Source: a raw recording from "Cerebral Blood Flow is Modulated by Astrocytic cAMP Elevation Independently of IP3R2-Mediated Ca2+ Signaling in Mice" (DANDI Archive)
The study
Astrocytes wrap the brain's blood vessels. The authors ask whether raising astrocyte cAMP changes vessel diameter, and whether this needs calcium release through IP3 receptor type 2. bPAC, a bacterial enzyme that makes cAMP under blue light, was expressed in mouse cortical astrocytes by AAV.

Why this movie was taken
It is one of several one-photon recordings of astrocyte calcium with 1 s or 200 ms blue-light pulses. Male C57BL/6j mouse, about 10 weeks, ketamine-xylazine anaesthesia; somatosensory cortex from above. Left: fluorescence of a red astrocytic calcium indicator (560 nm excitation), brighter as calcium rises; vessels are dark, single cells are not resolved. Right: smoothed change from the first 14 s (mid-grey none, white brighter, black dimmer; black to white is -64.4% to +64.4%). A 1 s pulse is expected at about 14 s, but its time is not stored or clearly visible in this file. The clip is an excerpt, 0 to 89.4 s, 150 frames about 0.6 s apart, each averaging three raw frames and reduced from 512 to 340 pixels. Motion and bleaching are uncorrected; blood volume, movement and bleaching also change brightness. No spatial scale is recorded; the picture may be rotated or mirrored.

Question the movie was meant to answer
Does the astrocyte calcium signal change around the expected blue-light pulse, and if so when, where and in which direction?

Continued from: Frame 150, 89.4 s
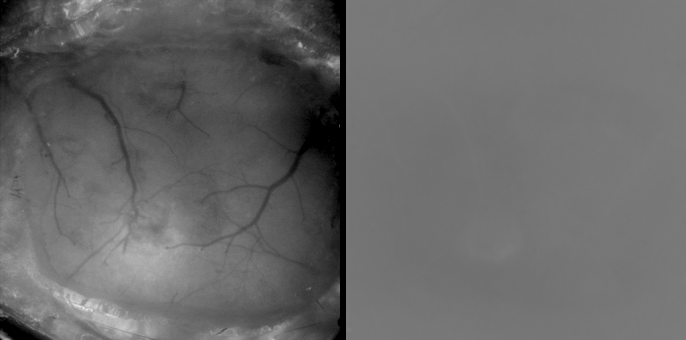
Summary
Cortical astrocytes form a mesh whose endfeet wrap blood vessels. bPAC lets blue light make cAMP inside them, and the red indicator reports their pooled calcium. The astrocytes stayed within 1% of baseline until 13.2 s. A near-even lift at 13.8-14.4 s, including reflective margins, was probably the blue pulse itself. Calcium then appeared to rise across the exposed cortex from about 15.0 s, steeply by 15.6 s, and crested near 16.8-17.4 s at about 64-67% beside the central vessel and 41-46% around the branching vessel; only beyond the central vessel's tip is the peak hidden by clipping. Regions reached half-rise within about half a second of each other and no wave travelled, which fits many cells being driven together. As clearance overtook release, the signal fell fast, to 26-37% by 21.0 s. The fall bent near 25 s into a slow, almost straight decline: 8-13% at 46.8 s, baseline between about 69 and 76 s, and 4-7% below it at the end. No second event followed, and the resolved pial trunks kept their calibre within about 2%.

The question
Yes: the astrocyte calcium signal increases after the expected pulse. It begins about 1 s after the probable light onset, crests near 17 s and decays over tens of seconds. It spans the exposed cortex and is strongest beyond the central vessel's tip (16.2 and 21.0 s). The pulse time is inferred, but three other 1 s or 200 ms recordings I compared, timed from light leak, put its start at 14.2 s. In the same mouse, a 200 ms pulse gave a similar rise after the light was over. Photoactivation of the indicator is an unlikely cause: in R-GECO1 it halves in under 1 s (PMC3586699), though this indicator's photophysics are not recorded. In naive mice, blue light raised no astrocyte calcium but did dilate arterioles under ketamine-xylazine (PMC5290324), so blood volume could still shape the signal. Dependence on cAMP or IP3R2 remains untested.

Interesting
First, astrocytes beyond the central vessel's tip gave the largest fractional response, in a fixed place, and were the last to return to baseline. They may express more bPAC or indicator near an AAV injection site, or be more excitable. The pattern is certain, its cause is not; histology of both proteins, or varying the light dose, would test this.

Second, recovery has two phases. The fast fall suggests self-limiting release through store depletion or receptor inactivation, since bPAC activity decays over about 10 s in the dark (PMC8522238). The slow phase may track lingering cAMP: after a 200 ms pulse in the same mouse the peak was similar, but the signal reached baseline near 50 s, over 20 s sooner. That is one pair of recordings, so confidence is moderate. A cAMP sensor, graded pulses, IP3R2 knockout and indicator-only controls would help.

Third, the signal ends below baseline, most deeply on the strongly responding side of the central vessel. Steady bleaching fits poorly: the dip is uneven, and in the 200 ms recording it stays flat for the last 15 s. A calcium undershoot, extra blood in unresolved microvessels or bleaching by the pulse itself remain possible, with low confidence. No-pulse recordings, haemoglobin-insensitive imaging and two-photon diameter measurements would separate these.

